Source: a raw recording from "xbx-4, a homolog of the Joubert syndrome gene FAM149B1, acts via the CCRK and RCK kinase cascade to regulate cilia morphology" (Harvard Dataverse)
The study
The authors filmed GFP-tagged XBX-4 in sensory cilia of live worms, wild type or lacking normal dyf-18 (DYF-18 is the worm's CCRK kinase), in amphid, phasmid and AWA neurons. Movies were used to make kymographs and measure particle velocities.

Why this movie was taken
It is one of several dyf-18 mutant recordings of amphid cilia, in the head. The deposit includes recordings used for kymographs and others filed as not moving or discarded; which group this one belongs to is not stated. Grey is XBX-4::GFP, inferred from the file name to be expressed from the xbx-4 promoter; dendrites and tissue autofluorescence may also appear. Single plane, one channel, 512 x 512 px, 0.133 µm per pixel; 227 frames 0.302 s apart, 0 to 68.3 s, each the mean of three raw frames. No stimulus is recorded; age, immobilisation and body orientation are unknown. Contrast is fixed with gamma 0.51, without bleach correction, so bright spots may clip. The stack was probably motion-aligned: moving black borders and whole-image jumps or rotations can be artefacts.

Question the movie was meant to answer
Where is XBX-4::GFP in dyf-18 mutant amphid cilia, and do any particles move along them, and if so how?

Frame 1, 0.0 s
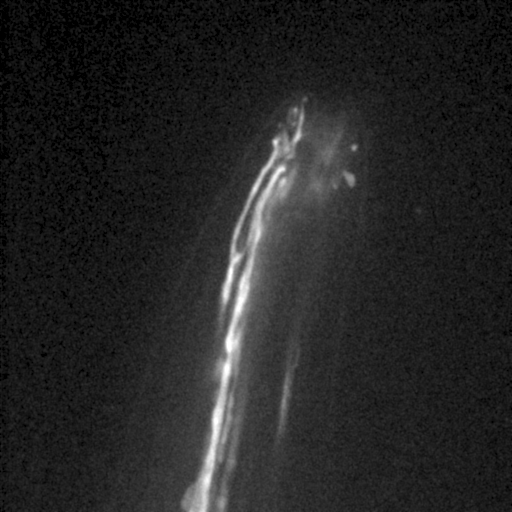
Amphid sensory neurons send long dendrites to the nose, and each ends in a cilium, a microtubule-based antenna for sensing chemicals. In wild-type channel cilia, typically about 7 to 8 µm long, kinesin-2 motors carry IFT trains from the base toward the tip and dynein returns them. DYF-18, the CCRK kinase, is known from other work to restrict cilium length, partly through IFT (PMC9391949). This recording asks where XBX-4::GFP sits without normal DYF-18 function, and whether it travels.

At the start, XBX-4::GFP fills much of the distal dendrite bundle, which runs tens of micrometres back from the nose. Most of the bright length must be dendrite. The inner strands finish in bright, blunt ends about 10 and 11.5 µm behind the nose tip, within the 9.3 to 12.6 µm where wild-type channel cilia begin (PMC3965213), so these are probably amphid ciliary bases. The outer strand ends farther forward, about 7 µm from the tip, and a thin process reaches the nose; these may be labial or cephalic endings. XBX-4 therefore probably enters some cilia, but it is not confined to them. Uneven dendritic swellings could be varicosities, overlapping neurites or local protein accumulations. The fainter process alongside may belong to the opposite amphid, out of focus. A single frame cannot show transport, and movement in the enlarged region would be dendritic rather than ciliary.

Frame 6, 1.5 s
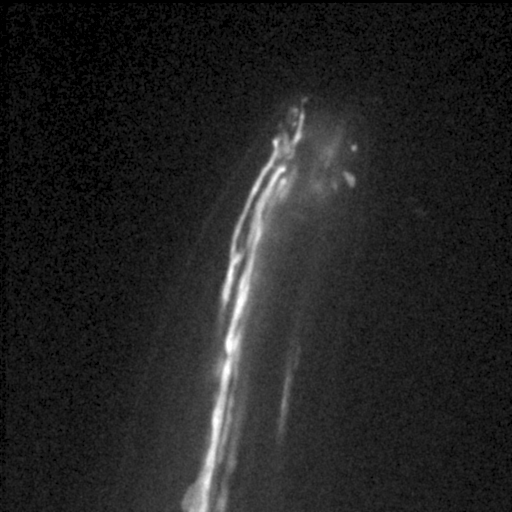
XBX-4::GFP holds its distribution over these 1.5 s: the dendritic swellings, the bright presumed ciliary bases and the thin processes at the nose all stay in place, and no particle can be followed along a cilium.

The interval is short but informative. In wild-type channel cilia, anterograde IFT typically runs at about 0.7 µm/s in the middle segment and 1.2 µm/s distally, so a train would advance roughly 1 to 2 µm, enough to see if it were bright and isolated. The dendritic swellings are therefore not fast-moving cargo at this moment; they are more likely varicosities, crossing neurites or a slowly exchanging pool. Dim trains could still pass unseen against this steady signal, so the absence of visible movement does not yet show that DYF-18 loss stops XBX-4 transport.

The clearest thin process spans roughly 5.5 to 8 µm, depending on where its base lies. It begins closer to the nose than amphid channel cilia normally do, so it may belong to another sense organ, and its length cannot test the elongation reported elsewhere after dyf-18 loss (PMC9391949).

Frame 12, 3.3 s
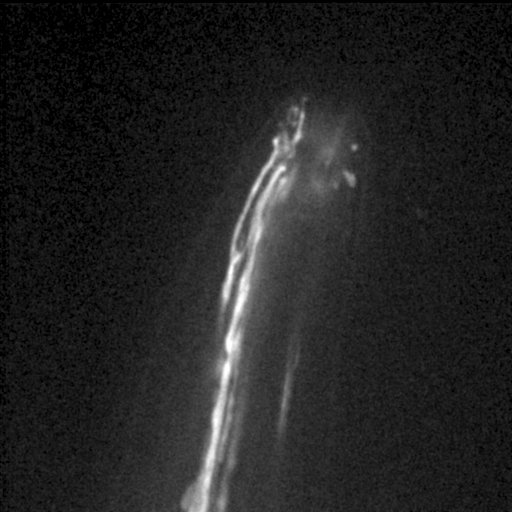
The amphid neurons keep XBX-4::GFP in the same places for another 1.8 s. The dendritic swellings, the presumed ciliary bases and the thin processes at the nose all persist, and no spot advances or returns along a cilium from frame to frame. Small brightness differences near the ciliary tips are no larger than flicker.

Across the 3.3 s so far, a train at wild-type speeds would have covered about 2 to 4 µm, a large part of a cilium. The stable dendritic swellings therefore look increasingly like varicosities, neurite overlaps or a retained pool rather than cargo in steady transit. In the cilia, XBX-4 could be mostly stationary or diffusing, or riding trains too dim or too closely spaced to resolve, so impaired transport remains unproven.

The compact spots across the nose also stay put. They may be ciliary bases or dendritic endings of the opposite amphid, whose dendrite lies largely out of focus.

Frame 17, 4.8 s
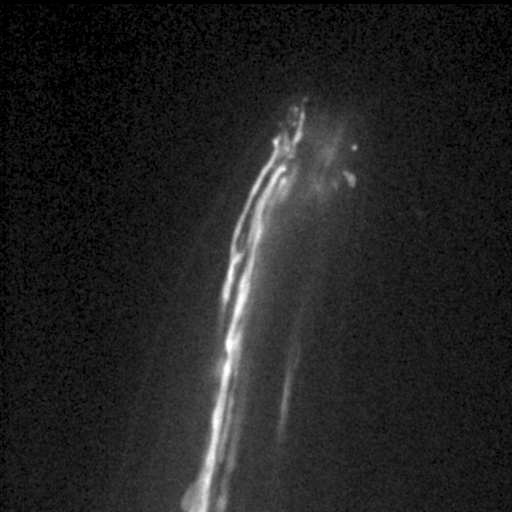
XBX-4::GFP keeps the same distribution for another 1.5 s. The dendritic swellings, presumed ciliary bases and thin processes at the nose all hold their places, and no particle can be followed along a cilium in either direction.

At 4.8 s in total, a train at typical wild-type speeds would have had time to cover about 3 to 6 µm, most of a channel cilium. Still, a steady profile does not mean that every molecule is stationary. Freely diffusing XBX-4 could exchange within the cilia and dendrites without changing their brightness, and closely spaced trains would blur into an even line. The fixed swellings fit varicosities or neurite overlap filled by such a pool, though locally anchored protein would look the same. Without DYF-18, XBX-4 still appears to reach the thin ciliary processes, but whether IFT carries it there remains open.

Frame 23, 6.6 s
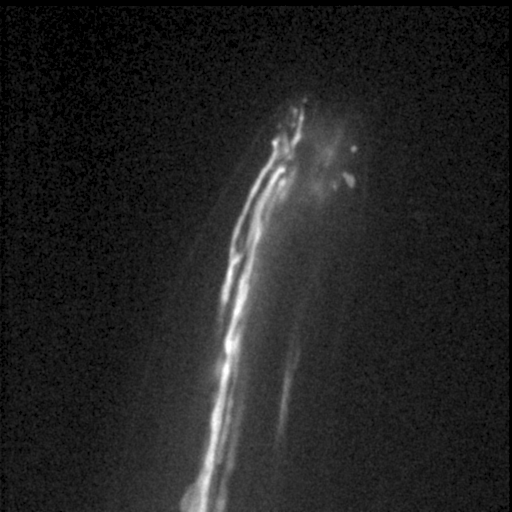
XBX-4::GFP stays where it was for another 1.8 s. The swellings and the small side spur on the dendrite bundle, the presumed ciliary bases and the thin process reaching the nose all persist, and no spot can be followed along a cilium. The spots among the ciliary tips vary slightly in sharpness, without a consistent direction, which focus or flicker could explain.

By 6.6 s, a train at typical wild-type speeds would have covered about 5 to 8 µm, close to the full length of a channel cilium. A bright, isolated train starting at the base should therefore have been visible in transit. Sparse, dim or crowded trains remain possible.

In other work, CCRK loss disturbs how kinesin-2 motors are deployed along the cilium, so slow or poorly loaded trains are plausible here, but this movie does not yet separate that from diffusing or anchored XBX-4.

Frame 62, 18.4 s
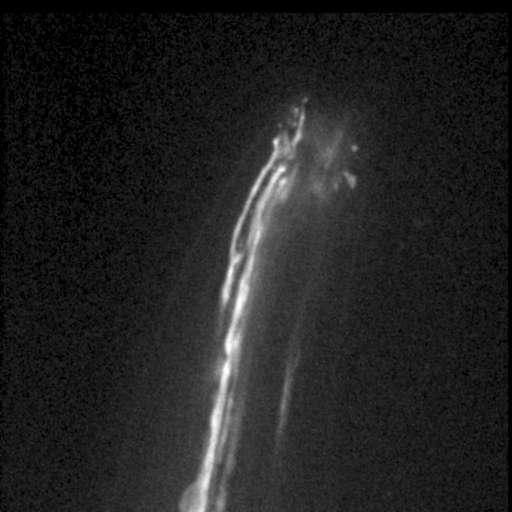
The amphid neurons keep XBX-4::GFP in the same overall pattern for another 11.8 s. The dendritic swellings and side spur, the presumed ciliary bases and the thin process to the nose tip all hold their places, and no particle can be followed along a cilium.

At typical wild-type IFT speeds, a train would have covered about 8 to 14 µm, at least one full channel cilium. The ciliary pattern therefore persists for longer than a train's transit: it reflects retained protein or a pool whose entry and exit balance, not one passing group of trains. The dendritic swellings are now even less likely to be fast-moving cargo, leaving varicosities, neurite overlap or anchored protein.

The dendrites look slightly dimmer, probably from bleaching, and the compact spot in the presumed opposite amphid changes outline, probably through a small focus change. Neither shows XBX-4 redistributing, and dim or crowded trains remain possible.

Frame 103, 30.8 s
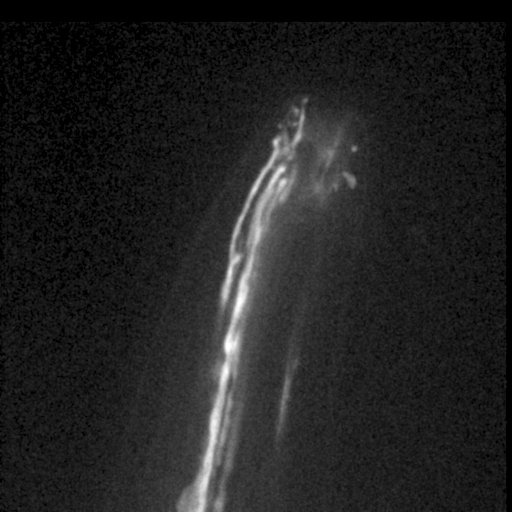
The amphid neurons still hold XBX-4::GFP in the same pattern 12.4 s later, so the swellings and side spur on the dendrites are now at least 30 s old and best read as lasting features, not passing cargo. The thin process still carries signal to the nose tip, dimming only about as much as the dendrites, with no build-up along it. Without normal DYF-18, the ciliary pool therefore looks retained or balanced on this timescale, with no particle that can be followed along it.

A slow focus drift probably explains the new detail. Behind the blunt ends seen from the start, the inner dendrite bundle now resolves more clearly into parallel strands, supporting the idea that several neurons end there. On the opposite side, faint thin streaks sharpen among the compact spots while the outermost spots fade; the streaks are probably cilia of the other amphid, which would put XBX-4 in both sets. Neither change shows protein moving, and dim or closely spaced trains remain possible.

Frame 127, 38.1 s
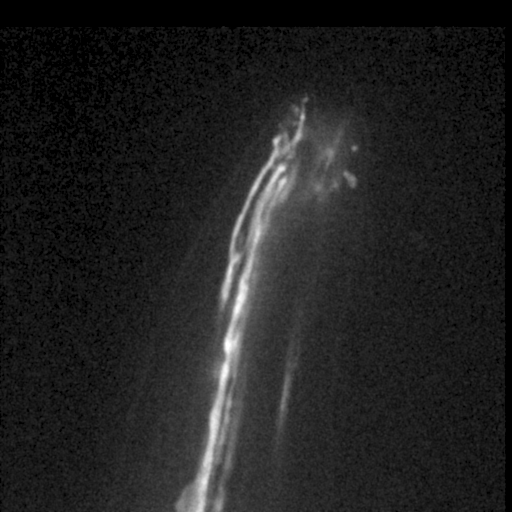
The amphid neurons keep XBX-4::GFP in the same compartments for another 7.3 s, with no net shift toward the ciliary tips or back to the bases. The dendritic swellings, the blunt presumed ciliary bases and the thin process to the nose all persist, and no particle can be followed along a cilium. At 38 s, this outlasts several wild-type transit times, so the ciliary pool is either retained or kept level by balanced entry and exit. A progressive pile-up at the tips, which could occur if return transport lagged well behind delivery, is not visible without normal DYF-18.

A thin oblique link now stands out between the nose-tip process and the outer strand, beside that strand's hooked end. The two may be one neuron, or two neurites that overlap in projection. The opposite amphid's streak keeps sharpening while its outermost compact spots fade, so the link probably emerged through the same slow focus drift rather than by growth or protein movement. The dendrites have dimmed by roughly a tenth, probably from bleaching. Dim or closely spaced trains remain unexcluded.

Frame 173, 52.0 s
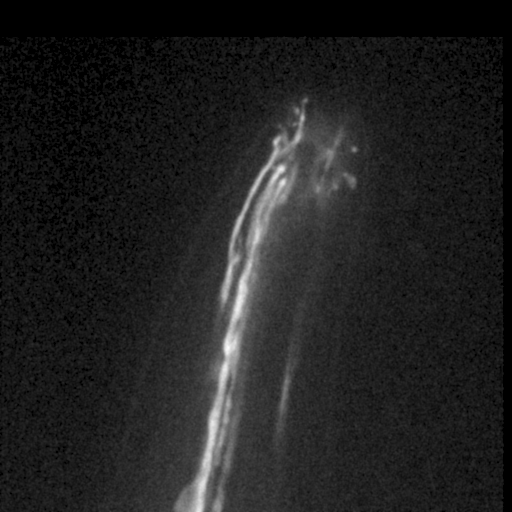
The amphid neurons keep XBX-4::GFP in the same compartments for another 14 s, and no particle can be followed along a cilium. The dendritic swellings, presumed ciliary bases and thin process to the nose tip have now lasted 52 s without the protein visibly draining from the cilia, beyond the dimming shared with the dendrites, or piling up at their ends.

The streaks of the opposite amphid have continued to sharpen, and the link between the outer strand and nose-tip process is clearer, while the compact spots nearest the opposite side of the head have lost about a quarter of their brightness. Opposite changes in neighbouring structures fit a steady focus drift, not XBX-4 passing from one to another. In the opposite amphid, compact spots are now better resolved behind a thin streak, and together they span about 9 to 10 µm in projection. That fits ciliary bases with a cilium ahead of them, so XBX-4 probably enters cilia on both sides without normal DYF-18. Whether IFT, diffusion or anchoring maintains that pool remains unresolved.

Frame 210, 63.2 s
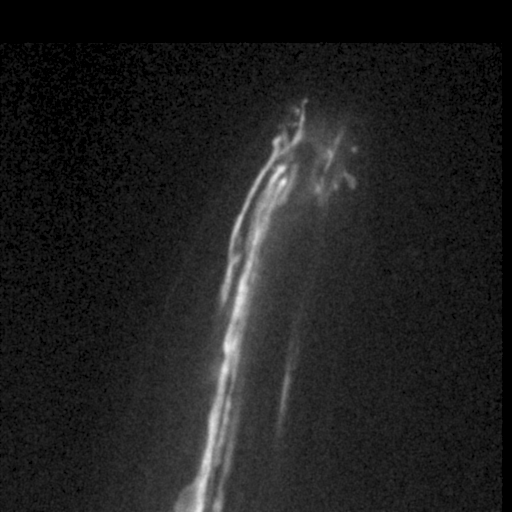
Without normal DYF-18, the amphid neurons keep XBX-4::GFP in the same dendrites, presumed ciliary bases and nose-tip processes for another 11.2 s, and no particle can be followed along a cilium. The pattern has now lasted 63 s, which tests slow transport too. At only 0.05 µm/s, the persistent swellings and spots would have shifted about 3 µm, yet they hold their places relative to one another. The visible features are therefore not slowly creeping cargo; dim or crowded trains, and freely diffusing protein, remain possible.

The inner strands still finish in bright, blunt ends, and no thin process can be traced confidently forward from them. Their cilia may lie out of focus, or XBX-4 may be concentrated at their bases and sparse beyond; this plane cannot distinguish these. The opposite amphid's streak is slightly crisper and the dendrites slightly dimmer, probably through focus and bleaching rather than XBX-4 redistribution.

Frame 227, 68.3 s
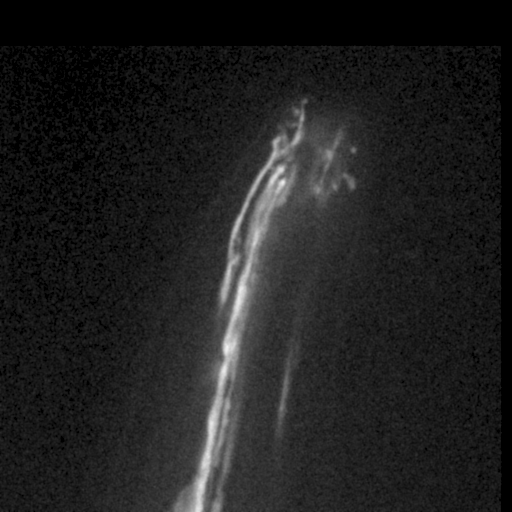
The amphid neurons end the recording with XBX-4::GFP where it began: in the dendrites, at the presumed ciliary bases and in the thin nose-tip process. In these last 5 s a wild-type train could have covered about 4 to 6 µm, yet no particle can be followed along a cilium, and the small differences in sharpness fit focus or flicker.

Over 68 s, the thin nose-tip process dims by about a fifth and the dendrites by about a sixth, as bleaching and focus drift could produce, with no pile-up at its end. Loss of normal DYF-18 therefore does not visibly prevent XBX-4's ciliary entry, if those processes are cilia. A diffusing pool or anchored protein would explain this most simply. A train adding a fifth to the local signal should have stood out, except in the faint last 2 µm; dimmer or crowded trains remain possible.

The inner strands' blunt ends, about 10 and 11.5 µm behind the nose tip, remain the likeliest amphid ciliary bases. The outer strand and nose-tip process end too far forward for typical channel-cilium bases and more probably belong to a labial or cephalic neuron.

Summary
Amphid neurons extend dendrites to the nose, each ending in a microtubule-based cilium served by IFT: kinesin-2 carries cargo outward and dynein returns it. In other work, the CCRK kinase DYF-18 restricts cilium length, partly through IFT (PMC9391949). Here, without normal DYF-18, XBX-4::GFP fills long dendrites, marks blunt endings at the depth of amphid ciliary bases, and reaches thin nose-tip processes that are probably cilia, some more likely labial or cephalic. This arrangement lasted from 0 to 68.3 s, with no particle that could be followed along a process and no pile-up at the tips. By 18.4 s, a train at typical wild-type speeds could have crossed a channel cilium. Dendritic signal fell by about a sixth, probably through bleaching. A streak ahead of the opposite amphid's spots sharpened through most of the recording while the outermost spots there faded by about a third, which fits slow focus drift as well as bleaching. The persistent pattern fits anchored protein or a pool that exchanges without changing its overall distribution.

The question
The movie answers this partly. The frames at 0.0 and 68.3 s place XBX-4::GFP in dendrites, at presumed ciliary bases and in thin probable cilia; those at 52.0 and 68.3 s best show a likely cilium on the opposite side. Loss of normal DYF-18 therefore does not visibly abolish ciliary entry, if these identities are right. No moving particle, direction or speed can be assigned. The supplied kymograph crosses dendritic strands, so it supports only lasting dendritic features, but signal followed along the nose-tip process and the opposite streak also shows no clear slanted track. A train adding a fifth to the local signal at 0.7 µm/s should have stood out, except in the faint last 2 µm of the nose-tip process; dimmer or crowded trains remain possible. Two wild-type recordings read the same way gave no unambiguous track either, so no transport defect can be claimed.

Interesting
1. The inner dendritic strands end bluntly about 10 and 11.5 µm behind the nose tip, within the range where wild-type channel cilia begin (PMC3965213), yet no thin process clearly continues forward. In both wild-type recordings, and in three other dyf-18 recordings, fine processes do continue forward. Cilia out of focus are therefore a likely explanation; shortened cilia or sparse XBX-4 remain possible. Confidence is moderate for the endings, low for a defect. Transition-zone and axonemal markers in z-stacks, beside wild type, would test this.

2. The outer strand's ending looks hooked from the start, and from about 38 s a thin oblique link joins it to the nose-tip process. A bent or branched ending, a swollen base or two overlapping neurons could produce this; confidence is low. Single-neuron labelling or electron microscopy would distinguish them.

3. XBX-4 fills the dendrites, with swellings that stay put throughout. Wild-type recordings also show filled, uneven dendrites, so this does not require DYF-18 loss. Overexpression, a normal soluble pool or local anchoring could explain it. Confidence is high for persistence, low for cause. Endogenous tagging, a co-expressed cytosolic marker and FRAP in both genotypes would separate dendrite volume, overlap and retention.

